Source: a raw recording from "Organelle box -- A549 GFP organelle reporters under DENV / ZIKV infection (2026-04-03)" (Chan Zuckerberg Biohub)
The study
Live A549 human lung adenocarcinoma cells, each well carrying one GFP-tagged organelle marker, were imaged in 3D every 6 h on a spinning-disk confocal in two uninfected replicate wells, a dengue-virus well and a Zika-virus well. The collection allows organelles and cell state to be compared between infected and uninfected cells.

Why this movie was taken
It is one of 18 uninfected control fields with this marker (wells A1 and B1); this one is from well A1, with no virus added. Nobody chose it for what it shows. Left, grey: GFP-tagged LAMP1, a marker for lysosomes, as a maximum projection that may not span the whole cell depth; gamma 0.7, fixed contrast, brightest parts can saturate. Right, grey: label-free phase of the same field, one plane, reconstructed from brightfield. 0.352 µm per pixel. Four frames, at 0, 6, 12 and 18 h after the first frame; filming began a few hours after virus was added to the infected wells. Cells can move, divide or detach unseen between frames. No correction for bleaching, drift or focus was added. Machine-predicted nucleus and membrane channels are not shown.

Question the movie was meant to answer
Without virus, how do the LAMP1 signal and the cells' number, shape and position compare across 18 h, as a baseline for the infected wells?

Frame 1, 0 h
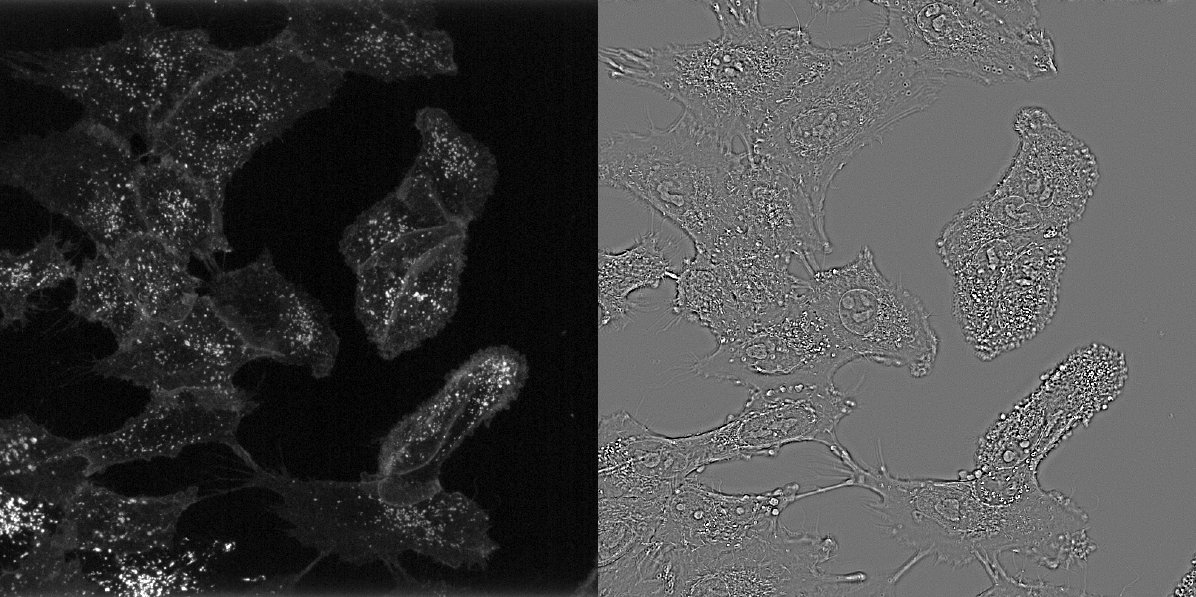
These A549 lung carcinoma cells are in ordinary interphase growth, and GFP-LAMP1 shows how each one arranges its degradative compartment. LAMP1 is a heavily glycosylated protein of the late endosome and lysosome membrane, where acid hydrolases digest endocytosed and autophagic cargo. In other work, kinesins carry these organelles outward and dynein draws them toward the nucleus, so their position tracks nutrient and signalling state (PMC9452499). Dengue and Zika viruses enter through acidifying endosomes, so this uninfected field shows how much lysosomes and cells vary without virus.

Most cells hold many separate puncta scattered through the cytoplasm. One cell at the cluster's free edge gathers its lysosomes to one side of its nucleus, and two cells at the lower left carry far brighter puncta, probably from higher marker expression or a larger lysosomal load. LAMP1 also faintly outlines cell borders and contacts, which fits a plasma membrane pool delivered by secretion or lysosome fusion, perhaps increased by overexpression.

The cells are subconfluent: a loose, spread sheet linked by thin processes, a compact island of a few cells, and an elongated body lying against a flatter neighbour. A LAMP1-lined contact runs lengthwise through the elongated body, so it may be two cells side by side. Phase shows intact nuclei with nucleoli and no obvious mitotic rounding, leaving open space to migrate and divide into.

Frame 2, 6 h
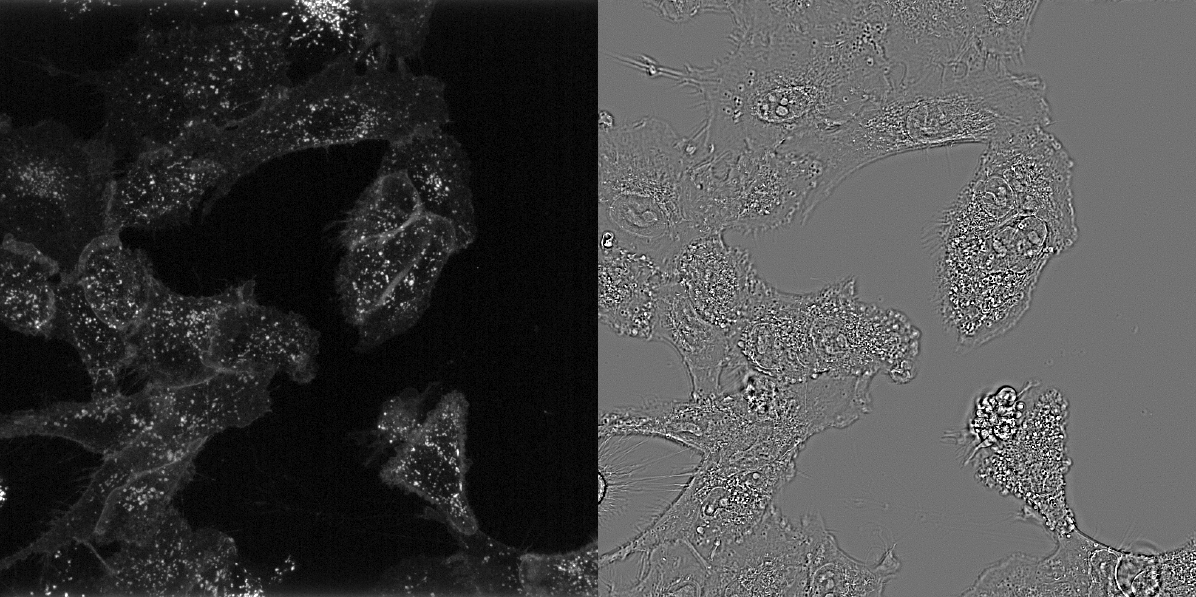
The cells have migrated and exchanged neighbours while most keep their lysosomes dispersed, so large positional change occurs here without virus. The compact island stays nearly in place, which argues against large stage drift, and a cell stretched out from the upper sheet now reaches its top. Its LAMP1-lined contacts are still present, so these cells have stayed joined across the interval. The free-edge cell, if it is the same one, still has lysosomes on its outward side but spread more widely, as expected for organelles shuttling on microtubules. Most of the very bright LAMP1 at the lower left has gone from view, while another bright cell shows at the top edge.

Beside a wedge-shaped cell near the lower right, a refractile, blebbed cluster about 20 µm across is probably an apoptotic cell. It still carries LAMP1 at about the level of that neighbour, so the dying cell has kept its membranes and marker. It may come from the elongated body seen there before, but its origin is lost in the 6 h gap. A smaller refractile patch lies within the central group. At the left edge, a rounding cell with bright lysosomes trails radiating retraction fibres, and could be entering mitosis or detaching. A rounded, refractile swelling about 16 µm across at the lower right belongs to a cell still spread along its neighbour, so it is more likely a thick cell body than a detaching cell. Neither shows resolvable chromosomes.

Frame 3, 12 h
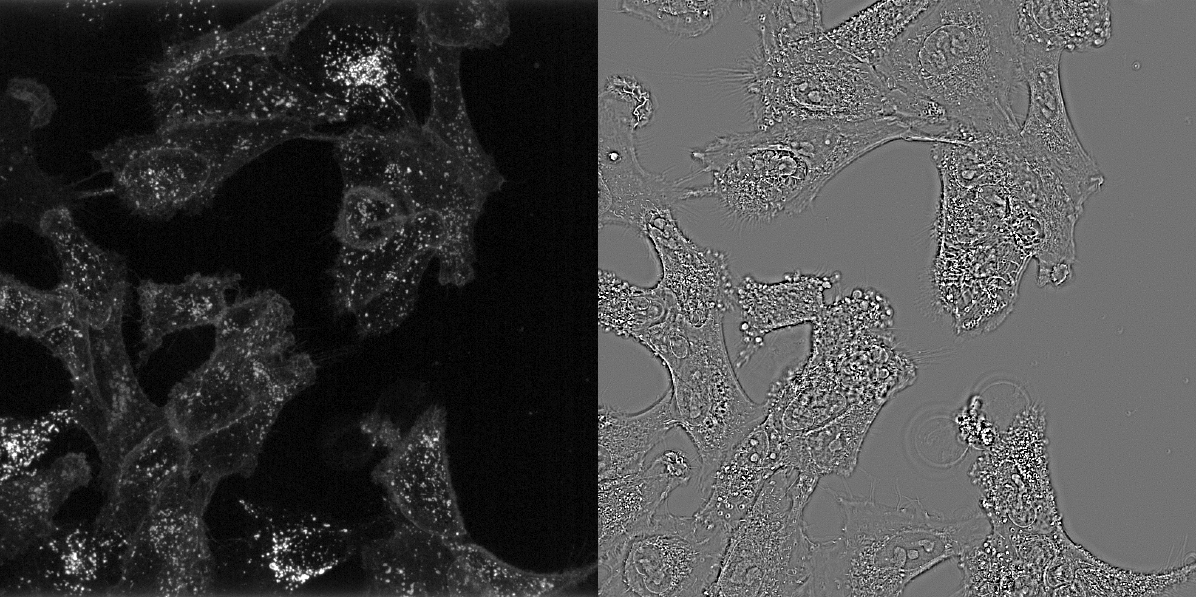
The cells keep migrating and remodelling their contacts. The left-hand sheet has loosened into elongated cells joined by narrow bridges, with cell-free gaps where cells were previously closely packed. Actomyosin pulling and adhesion turnover probably drive this. A spindle-shaped cell now links the compact island to cells above, and the island's LAMP1-lined contacts have rearranged, with one now closed into a ring about 19 µm across around a group of puncta.

Lysosomes stay punctate, but their load differs greatly between neighbours. A flat cell advancing from the top edge packs very bright lysosomes beside its nucleus, and several bright cells now occupy the lower left and bottom. Entry from outside the field can explain much of this. Mean LAMP1 over the field is only about a tenth above its 6 h level and close to that at 0 h, so individual cells need not have made more LAMP1.

The dying cell has changed its form of death. Its refractile cluster has shrunk to about half its former area, and two thin-walled, nearly empty spheres, each close to 20 µm across and only faintly outlined by LAMP1, now bulge from it. This fits apoptosis passing into secondary necrosis, in which other cells bleb and then balloon as gasdermin E permeabilises the plasma membrane (PMC5216131); nothing here reports that protein. The neighbour stays attached.

The rounded profiles seen at 6 h are gone. The bright left-edge cell may have respread or divided, but no daughters can be traced; at the lower right a spread cell still occupies the same place.

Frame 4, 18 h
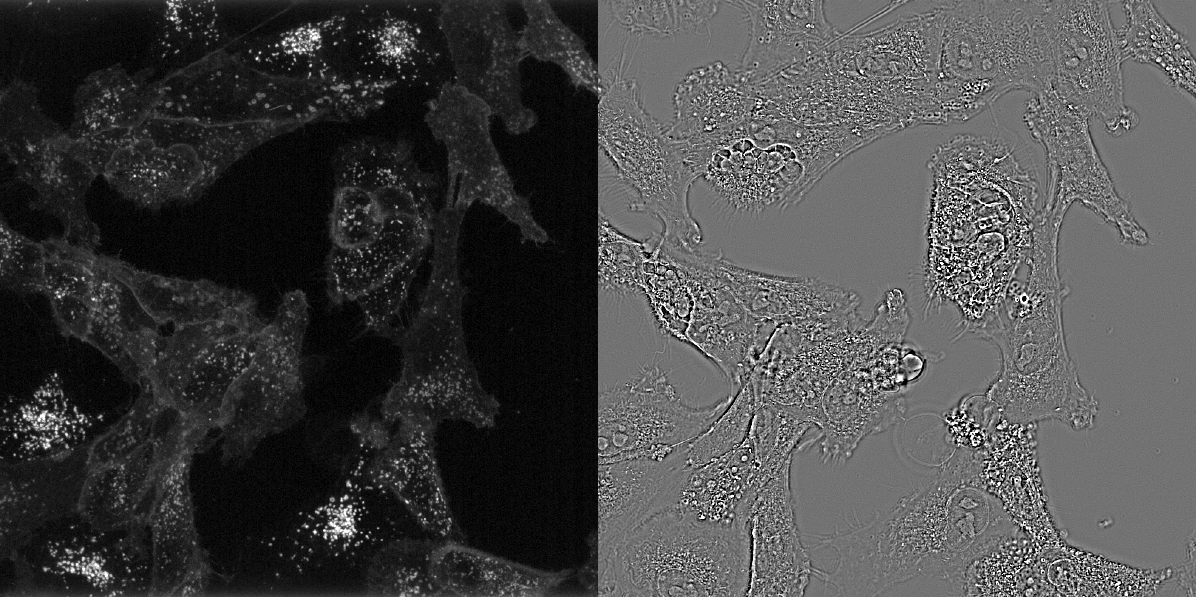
The cells are still crawling and trading neighbours, and this time contacts form as well as break. The left-hand cells have drawn up against the central group, nearly closing the gap between them, so the earlier loosening was reversible. The compact island has rounded into an oval and lost its broad attachment to the cells above. A long cell beside it now reaches down to the wedge-shaped cell, and another cell has entered at the upper right.

Very bright cells at the lower left and bottom have dense lysosome clusters near their nuclei, while neighbours stay dim, suggesting lasting differences in lysosomal load or marker expression. Near the top, two bright clusters lie in adjoining cells where one was obvious before. Their summed LAMP1 is within several percent of the earlier single cluster, each holding about half. That is what division of one cell would give, but no mitosis was caught and arrival of a second cell remains possible. In one upper cell some lysosomes are larger than usual, and one is drawn into a thin tubule.

The dead cell's remnants are not cleared: the refractile cluster is nearly unchanged in size and one thin-walled balloon still stands beside it, while the other has shrunk or been covered. An upper-left cell now bulges several large blebs, roughly 7–9 µm wide, along one side. LAMP1 outlines their scalloped margin, which was a smoother oval at 12 h, so they are probably plasma membrane blebs. With a refractile body on the central group, this may signal stress or death, which occur here without virus.

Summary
These A549 cells maintain a motile, loosely joined sheet while each carries its degradative compartment as many separate LAMP1 puncta. Their positions probably reflect a balance between outward kinesin and inward dynein transport. A fainter LAMP1 pool marks cell borders.

At 0 h the cells formed a spread sheet, a compact island and an elongated body, perhaps two cells, on a flatter neighbour. By 6 h they had migrated and exchanged contacts, a stretched cell had reached the island, a refractile, probably apoptotic cell lay beside a wedge-shaped one, and a rounding cell showed at the left edge. By 12 h the left-hand sheet had loosened into elongated cells, and the dying cell had shrunk and put out two thin-walled balloons about 20 µm wide. By 18 h the left-hand cells had drawn together again, the island had become oval and lost its broad upper attachment, and an upper-left cell was blebbing strongly.

Most lysosomes stayed dispersed throughout. A minority of very bright cells, prominent at 0, 12 and 18 h, had dense clusters, often near the nucleus at later times. Six-hour gaps hide the movements between these states.

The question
The movie answers it partly. All four frames show that, without virus, most cells keep punctate, scattered LAMP1, while load varies strongly between neighbours. Mean LAMP1 over the field is fairly steady, varying by about 13% with no steady decline, so bleaching is not obvious. The brightest signal is less steady: it falls by about a third from 0 to 6 h and recovers by 12 h, as a few very bright cells leave and enter. Saturation and focus further limit intensity comparison. Shape and position change greatly in every interval. Cells cover about 62–70% of the field throughout, so there is no collapse or large expansion, but overlapping cells and open edges prevent a reliable count. Division was never caught, though one bright cell may have divided between 12 and 18 h. At least one cell died without virus. This is one field of 18: another from the same well filled from about 65% to 96% coverage over the same 18 h.

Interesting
1. The brightest cells at 12 and 18 h are broad and flat, yet LAMP1 between their puncta and over the nucleus is about half that of dim neighbours or less. Marker expression alone might be expected to raise the diffuse and border pools too, so they may hold larger lysosomal mass. Senescent cells do gain lysosomal mass (PMC9577959), but cell-surface LAMP1 also rises in senescence (PMC12419843), which this pattern does not show, and division of the top bright cell would argue against it. Confidence is low, since thin regions look dim. Test with endogenous LAMP1, LysoTracker and senescence-associated β-galactosidase staining.

2. A LAMP1-lined ring about 19 µm wide encloses puncta within the compact island at 12 and 18 h, where an arched contact already stood at 6 h. It could be a cell-in-cell structure, because entotic vacuoles recruit LAMP1 in other work (PMC10787830), or simply a rounded cell's contacts seen in projection; ordinary contacts here carry LAMP1 as well. Confidence is low. Test with the original z-stack, a membrane dye and ROCK inhibition, which should block entosis.

3. The dying cell goes from a blebbed cluster at 6 h to a smaller one with balloons at 12 h, and its remnants are still there at 18 h. This suggests uncleared apoptosis passing into secondary necrosis; gasdermin E drives this in other cells (PMC5216131) and large membrane bubbles in drug-treated A549 cells (PMC10240660). Confidence is moderate for the sequence, low for the cause. Test with minute-scale imaging, annexin V with a membrane-impermeant dye, and gasdermin E knockdown.

